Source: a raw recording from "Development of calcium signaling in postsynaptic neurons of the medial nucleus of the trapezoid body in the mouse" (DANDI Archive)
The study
The medial nucleus of the trapezoid body (MNTB) is an auditory brainstem relay of glycinergic neurons, each driven by a giant glutamatergic synapse, the calyx of Held. Calcium was imaged in slices from mice aged one day to three weeks, spanning hearing onset at about day 12, during transmitter receptor agonists or trains of electrical stimuli, to ask how calcium signalling through these receptors changes during development.

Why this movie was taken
It tests DHPG, an agonist of group I metabotropic glutamate receptors, on a slice from a female mouse at postnatal day 14. Widefield GCaMP fluorescence brightens as calcium rises. Left: fluorescence at fixed contrast, not corrected for bleaching. Right: smoothed dF/F against the first 40 s, roughly corrected for regional bleaching; black is -4.8%, dark grey no change, white +14.3%. The 100 frames, every second raw frame, are about 6 s apart and cover 0 to 594.9 s. Drug time and dose, and scale, are not recorded. Motion is uncorrected: paired light and dark edges suggest tissue movement, slowly darkening cells may be bleaching, and bands or uniform shifts may be optical. Brief events may be missed.

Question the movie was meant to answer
Does calcium in MNTB cells change during a recording with DHPG at this age, and if so, when and in which cells?

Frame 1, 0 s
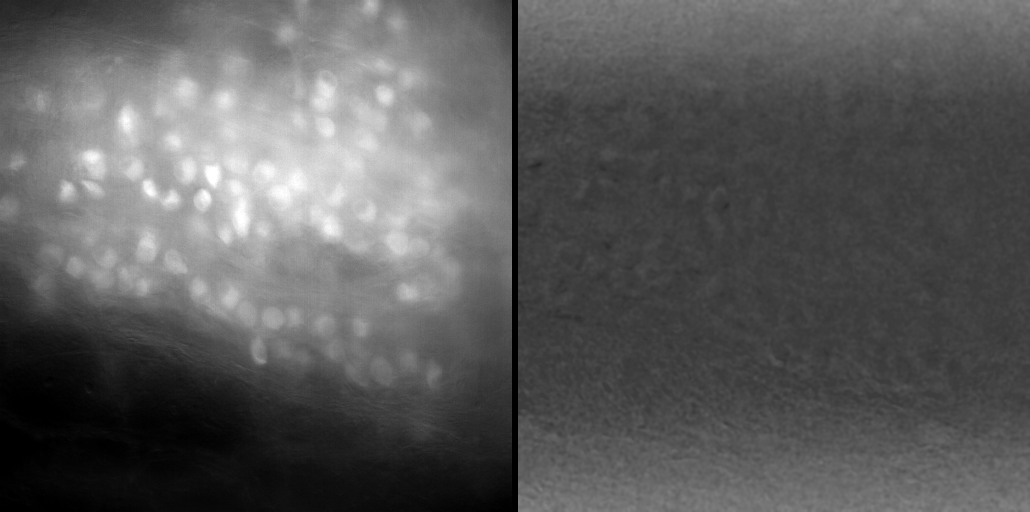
The principal neurons of the MNTB are at rest in this slice, two days after the usual onset of hearing. They appear as a dense band of round, compact cell bodies, bordered by tissue with little reporter signal that may be fibre tract or neighbouring brainstem. In the intact brain, one calyx of Held drives each of these neurons with fast glutamate transmission through AMPA and NMDA receptors, and the neuron turns that into precisely timed glycinergic inhibition of other auditory nuclei.

DHPG bypasses this fast route. It activates mGluR1 and mGluR5, which in other neurons act through Gq and phospholipase C to make IP3 and release calcium from the endoplasmic reticulum, often followed by entry across the membrane. The test is whether that pathway still works in these neurons at this age, and whether all of them share it.

GCaMP brightness differs greatly between cells, but one frame cannot separate resting calcium from expression level, depth or cell health. A few somata have a dimmer centre, probably a nucleus with less indicator. No soma stands out above baseline in dF/F; the pale bands along two edges cross cells and empty tissue alike, so they are probably optical.

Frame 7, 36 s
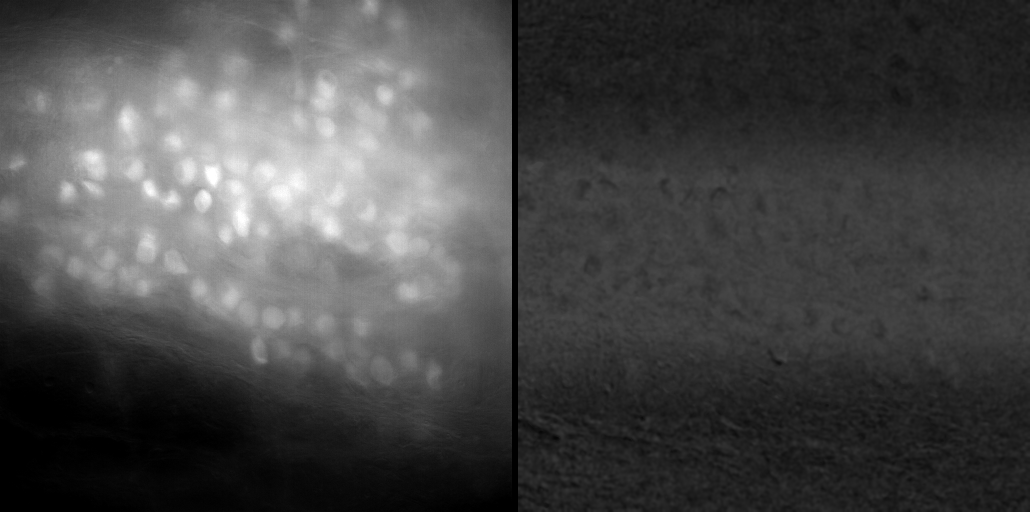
The MNTB neurons stay quiet through most of the baseline: no group of somata shows a calcium rise that lasts from one frame to the next. This fits a slice cut off from the cochlea, where the calyces have lost their normal drive. In other recordings, low-voltage-activated potassium channels also hold these neurons near rest and limit them to one spike per strong input, so little voltage-gated calcium entry is expected without stimulation.

From about 24 s, scattered somata become slightly darker than their surroundings in dF/F, some only as crescents along one side. Their gradual darkening, with one-sided edges, suggests indicator bleaching plus a small tissue shift rather than a fall in calcium. The broad bands reverse between frames and cross cells and cell-poor tissue alike, which supports the optical reading.

There is no sign yet of mGluR-driven store release. Since these frames help define the reference, a steady high resting calcium would not show.

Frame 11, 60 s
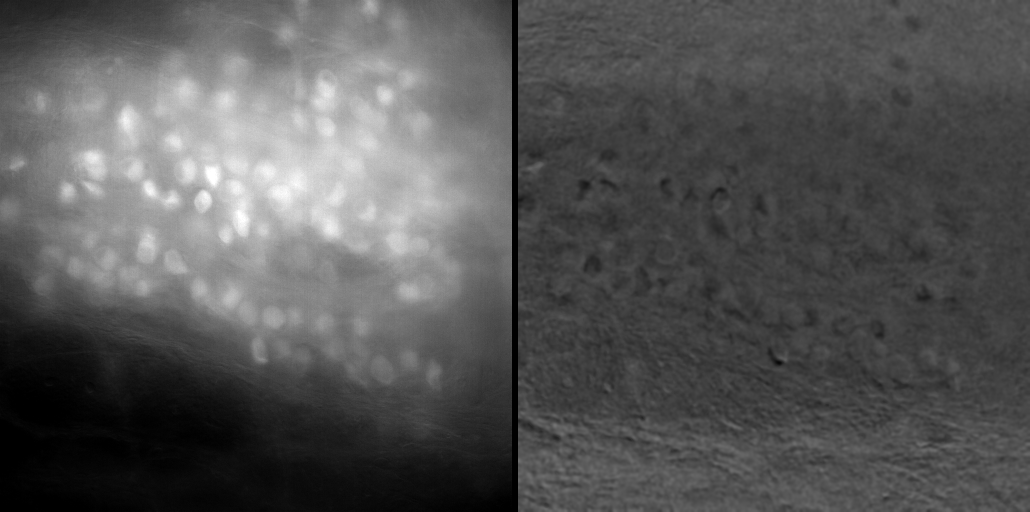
Most MNTB neurons still show no calcium rise after a minute, so there is no sign of a nucleus-wide group I mGluR response. If DHPG is already in the bath, it has either not reached an effective level or not engaged these cells; the movie cannot say which.

The exception to watch is a small cluster of somata on the edge of the nucleus, beside the cell-poor tissue. From about 42 s they become faintly paler than their neighbours and stay so to 60 s. A slow calcium rise in a few cells is possible, but the change is small, and some have dark edges beside them. Drift, a slight focus change or slower bleaching than the regional correction assumes could do the same.

Elsewhere the dark somata and crescents deepen gradually in the same cells, as continued bleaching and drift would produce. The abrupt brightening of the outer tissue at 60 s crosses cell-poor regions as a band, so it is probably optical.

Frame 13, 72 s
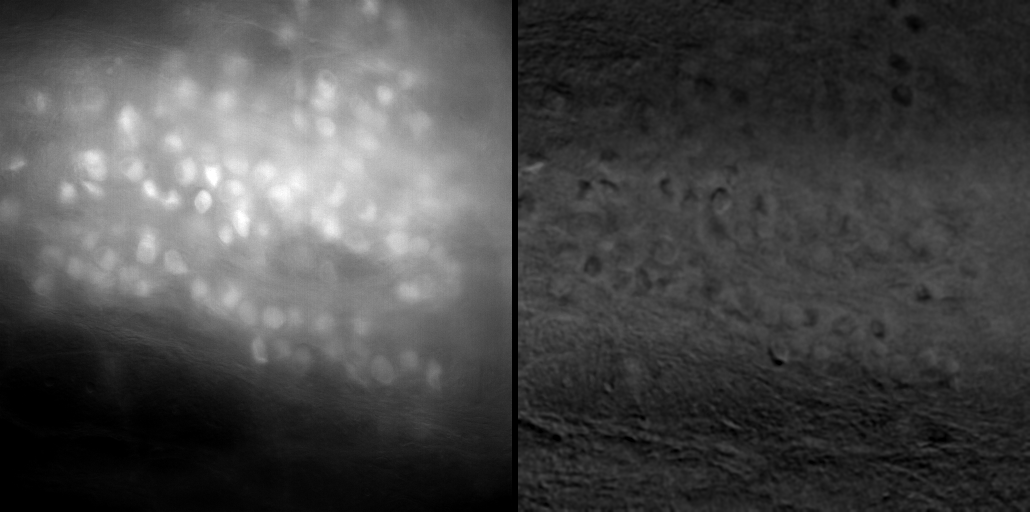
The MNTB neurons remain at rest through 72 s, with no soma showing a new calcium rise. The small cluster at the nucleus edge is still faintly paler than its surroundings, but it has neither brightened further nor recruited neighbours. A strong store release through IP3 would usually climb clearly within a few frames, so this plateau weakens the case for an mGluR response there, though a weak, sustained calcium entry cannot be excluded.

A short row of somata at the opposite margin of the nucleus becomes more distinctly dark. They were already faintly dark at 60 s, and the tissue around them darkens too, so faster bleaching or a focus change is likelier than a real fall in calcium. The outer tissue on both sides reverses from pale to dark by 66 s, including where there are almost no labelled cells, which again points to an optical cause.

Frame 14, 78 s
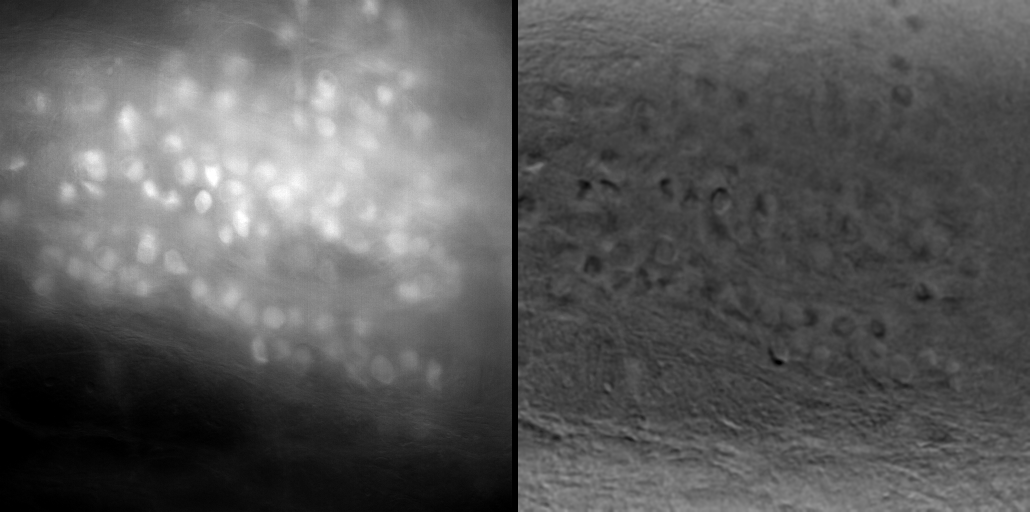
The MNTB neurons did not visibly change their calcium between 72 and 78 s. The outer tissue on both sides of the nucleus swings back from dark to pale, but the change spreads as a smooth band through regions with almost no labelled cells, so it is probably optical rather than a calcium wave in fibres or glia.

The row of somata at the far margin lightens along with the tissue around it. This strengthens the view that its deepening at 72 s was largely background, although the cells remain darker than their neighbours, as bleaching or a focus change would leave them.

The small cluster beside the cell-poor tissue is still only faintly paler than its surroundings, with no further rise and no recruitment. Dark crescents persist on the same somata, consistent with a lasting small displacement of the slice. Nothing yet indicates store release through group I mGluRs, and whether DHPG has arrived remains unknown.

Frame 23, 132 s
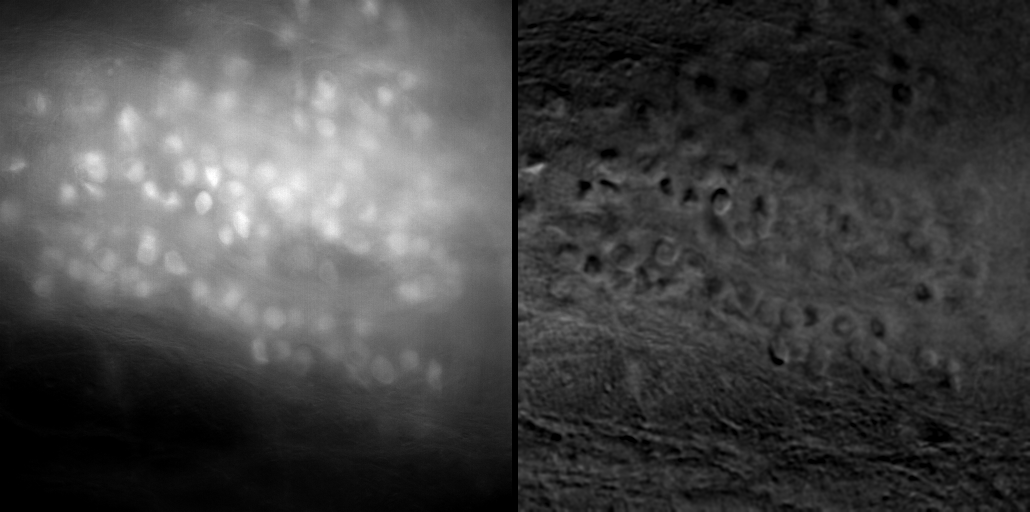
The MNTB neurons still show no sustained calcium rise through 132 s. What builds up instead is the existing pattern in the same somata: dark patches and crescents deepen slowly, and several cells pair a dark side with a pale one. At 114 s the whole slice jolts by a few percent of a soma diameter, so that rims and crescents sharpen all at once across the nucleus; by 120 s it has partly sprung back, leaving a small lasting offset. Calcium released from stores should brighten a soma more evenly than these paired edges, and would not carry the tissue with it. A disturbance of the bath could do this, but nothing here identifies its cause.

Some somata instead show a pale rim around a darker centre. A small focus change or slight cell swelling could produce this, but the frames cannot separate them.

The outer tissue darkens at 96 s, recovers by 102 s and is dark again at 132 s, across labelled and unlabelled regions together, so this is probably optical rather than a network-wide fall in calcium. The faintly pale edge cluster neither brightens steadily nor spreads, so a group I mGluR response there looks less likely. A weak response could still be hidden by the drift.

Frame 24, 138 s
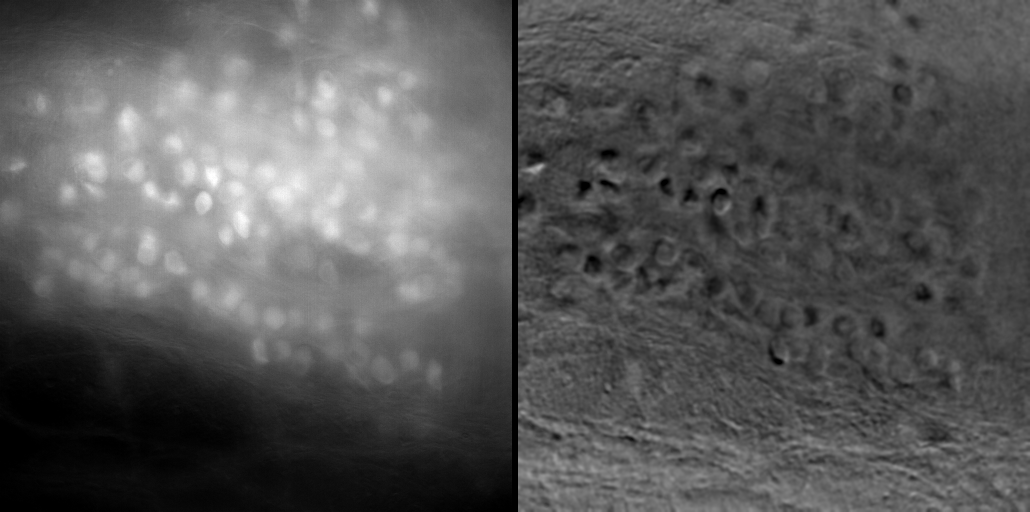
The MNTB neurons did not visibly change their calcium between 132 and 138 s. The same somata keep the same dark patches and paired dark and pale edges, including the shifted bright soma in mid-nucleus and the cell with a sharp dark crescent at the nucleus border, and no cell body fills in evenly as store release would make it do.

The tissue flanking the nucleus on both sides swings from dark back to pale within one frame. Young astrocytes elsewhere can respond to DHPG through mGluR5, but a glial response should pick out cells or spread as a wave. Here the change is smooth, strongest where labelling is sparse, and repeats earlier reversals, so it is probably optical. In such dim tissue, a small change in stray light gives a large dF/F.

A group I mGluR response is still not evident, with drug arrival unknown.

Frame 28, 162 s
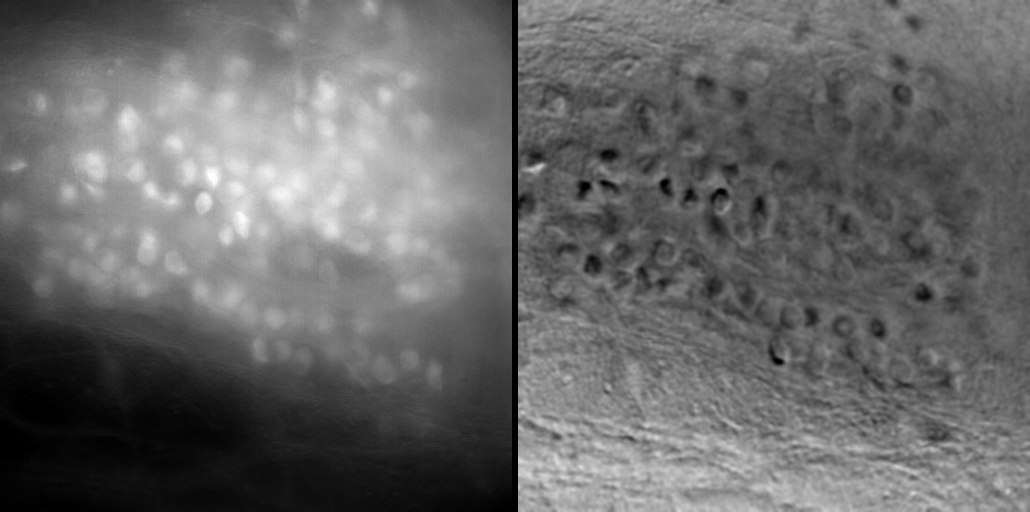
The MNTB neurons show no calcium rise of their own through 162 s, but the whole field is now brightening around them. From about 144 s raw fluorescence climbs smoothly, by some 5% in the cell-poor tissue and about 1% in the nucleus, where the rise outruns ongoing bleaching. The earlier reversals jumped within one interval and left mid-nucleus untouched; this rise takes tens of seconds and includes it.

A calcium rise in GCaMP-filled cells should add most light where the indicator is densest. Here the added light is similar in bright and dim tissue, and the cell-poor tissue looks strongest in dF/F mainly because it starts dim. No cell outline or travelling front appears. Extra light from the bath or optics is therefore likelier than principal-neuron calcium, although blurred signal from out-of-focus glia or fine processes cannot be excluded.

The timing matters: other DHPG recordings in this dataset also brighten diffusely from about 130-150 s. The rise may therefore mark the drug solution reaching the slice, but this is only a guess. The somata keep their dark patches and crescents and gain nothing over their surroundings, so no sign of IP3-driven store release accompanies it.

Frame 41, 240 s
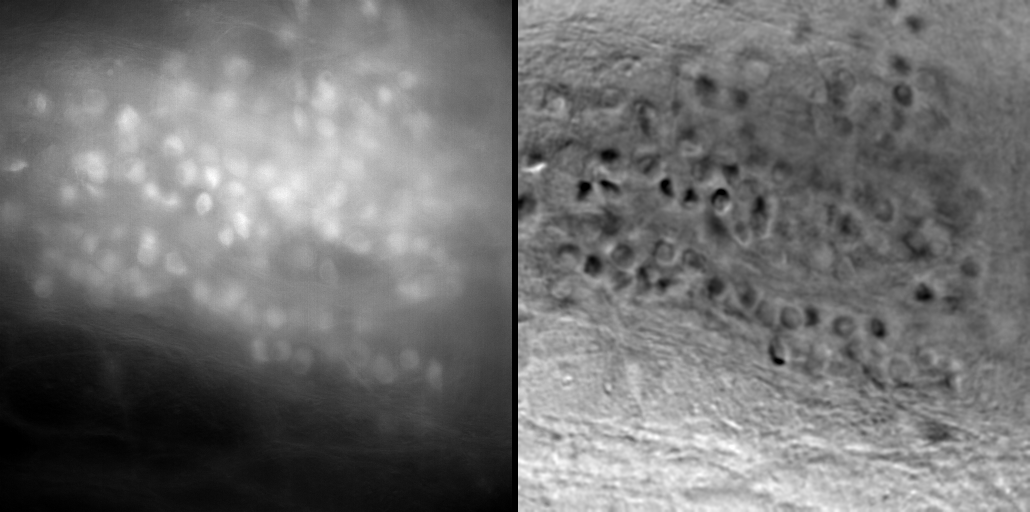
The MNTB neurons show no separate calcium rise through 240 s, although the whole field stays brighter than before. The diffuse brightening levels off at about 174 s and holds, raised by about 2-3% in the nucleus and 8-9% in the cell-poor tissue in dF/F. Over the same minutes the somata lose contrast against their surroundings at about the earlier rate, with neither a step up nor a step down. A nucleus-wide store release should have lifted them above the neuropil.

The outer tissue also dips at 216 s and recovers by 228-234 s, while mid-nucleus stays raised. The two events therefore have different causes: the dip resembles the earlier light reversals, and the plateau is a sustained change across the field. Extra light from the drug solution, changed illumination or blurred signal from unresolved glia remain possible; the lack of cell outlines makes the last least likely.

The slice is nearly still from 138 to about 204 s, which makes this a good interval in which to see a sizeable somatic rise. It then begins to drift again slowly. A brief or very weak response could still be missed. The fine streaks in the cell-poor side run along the tissue grain and stay in place, as slightly displaced fibres would look, rather than active axons.

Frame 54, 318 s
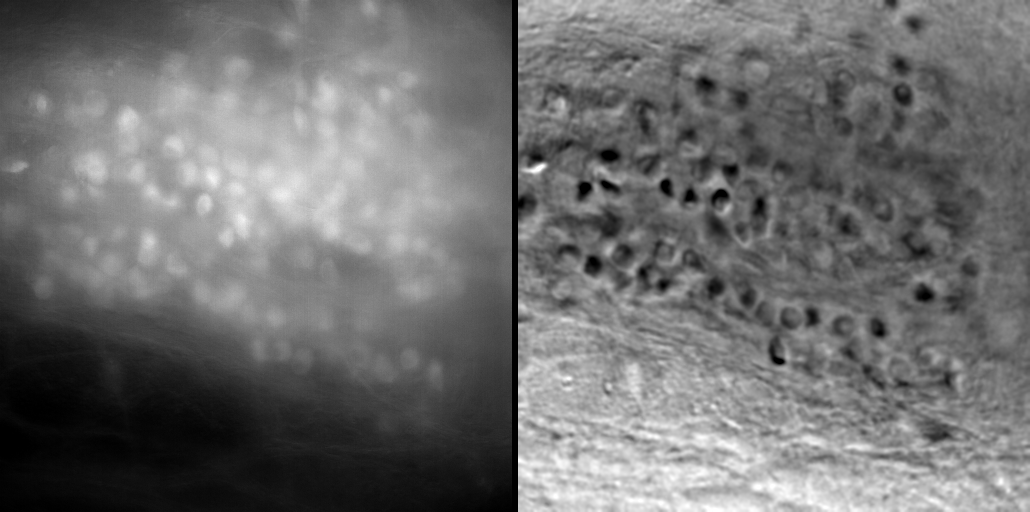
The MNTB principal neurons as a group still show no calcium rise through 318 s. The diffuse brightening of the field persists as a plateau, neither growing nor clearing. Beneath it, rims, crescents and dark patches deepen at a nearly constant rate and raw fluorescence across the nucleus dims, as bleaching and continued slow drift would produce.

The clearest local change is a single elongated cell in the cell-poor tissue beside the nucleus, tapering into what looks like a process. It had already become slightly paler than its surroundings during the first minute; its excess stayed near 2.7% while the slice was almost still, and now grows from about 3% at 246 s to over 4% at 318 s as drift resumes. A slow calcium rise is possible, but coming into focus or moving into place fits this timing better. It could be a glial cell or a scattered neuron; its shape cannot settle which.

A soma near one end of the nucleus behaves similarly, sharpening in outline as it brightens, and a rounded profile on the far side is also slightly paler. Their gradual changes look more like cells entering focus than a response to DHPG.

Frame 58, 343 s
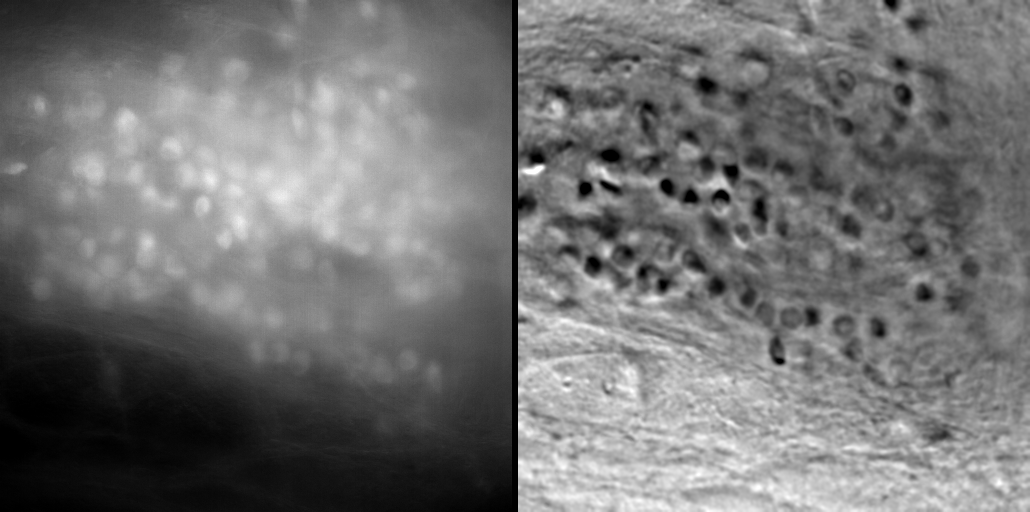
The MNTB neurons show no calcium rise through 337 s; then, at 343 s, the slice itself jolts. Raw fluorescence shows somata across the nucleus displaced together, by roughly a tenth of a soma diameter, and many dF/F rims and crescents change shape in the same frame. The crescent-marked cell at the nucleus border becomes a more complete dark profile, and several somata on the far side lose or redraw their rims. Store release would brighten cell bodies in place, without carrying the tissue with it. A disturbance of bath flow or tissue tension could cause such a jolt, but by itself it cannot time DHPG's arrival.

The diffuse brightening of the field holds through the jolt. The elongated cell in the cell-poor tissue reaches nearly 5% above its surroundings by 337 s, then in the displaced frame becomes a narrower pale strip with a dark flank and loses part of that excess. Its signal therefore depends strongly on position or focus, which weakens the case for a slow calcium rise there.

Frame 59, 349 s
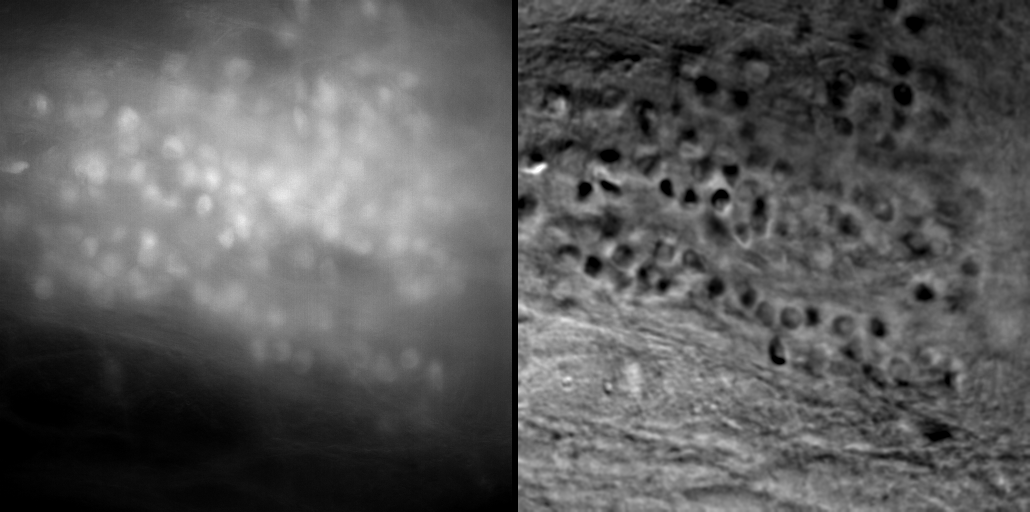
The MNTB slice springs back within one interval, and its neurons show no calcium rise that can be separated from the movement. By 349 s the somata have returned almost exactly to where they were at 337 s, so the displacement at 343 s was transient. The redrawn rims largely regain their earlier form, and the paired dark and pale edges that remain are those built up by the slow drift. Store release should brighten a soma without this directional pairing.

The flanking tissue darkens abruptly on both sides, by about 5-6 percentage points of dF/F, while mid-nucleus changes by about 1 point. This has the sharp onset and distribution of the earlier light reversals, so it is unlikely to be a shared calcium fall. A dark patch in the cell-poor tissue deepens with its surroundings.

The elongated cell recovers its broader pale outline and its excess over the surroundings as the slice returns, which confirms how much its signal depends on position or focus. A weak response is not excluded.

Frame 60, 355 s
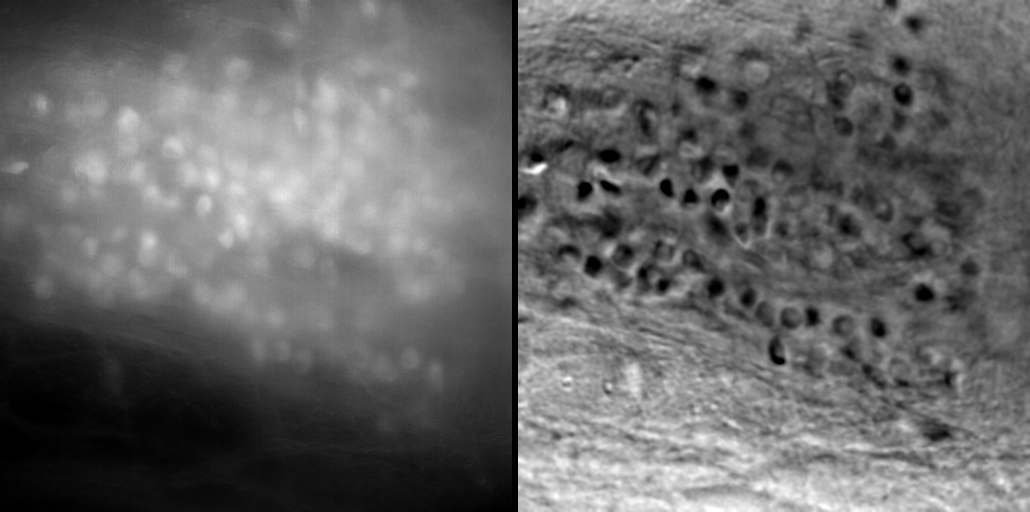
The MNTB neurons show no calcium rise between 349 and 355 s. The slice stays where it was before the jolt, apart from its usual slow drift, and dark patches and crescents keep the same shapes, including the cell at the nucleus border. No soma fills in evenly as store release through group I mGluRs should make it do.

The tissue flanking the nucleus turns paler on both sides within this single interval, most strongly where labelling is sparsest, while mid-nucleus barely changes. This reverses the darkening at 349 s and returns the field close to its earlier raised level. It has no cell outlines or travelling front, so a change in light remains likelier than a glial response.

The elongated cell in the cell-poor tissue keeps the same excess over its surroundings as both brighten, giving no support for a further calcium rise. The dark patch farther along that tissue also lightens with its surroundings, so its deepening at 349 s was mainly background.

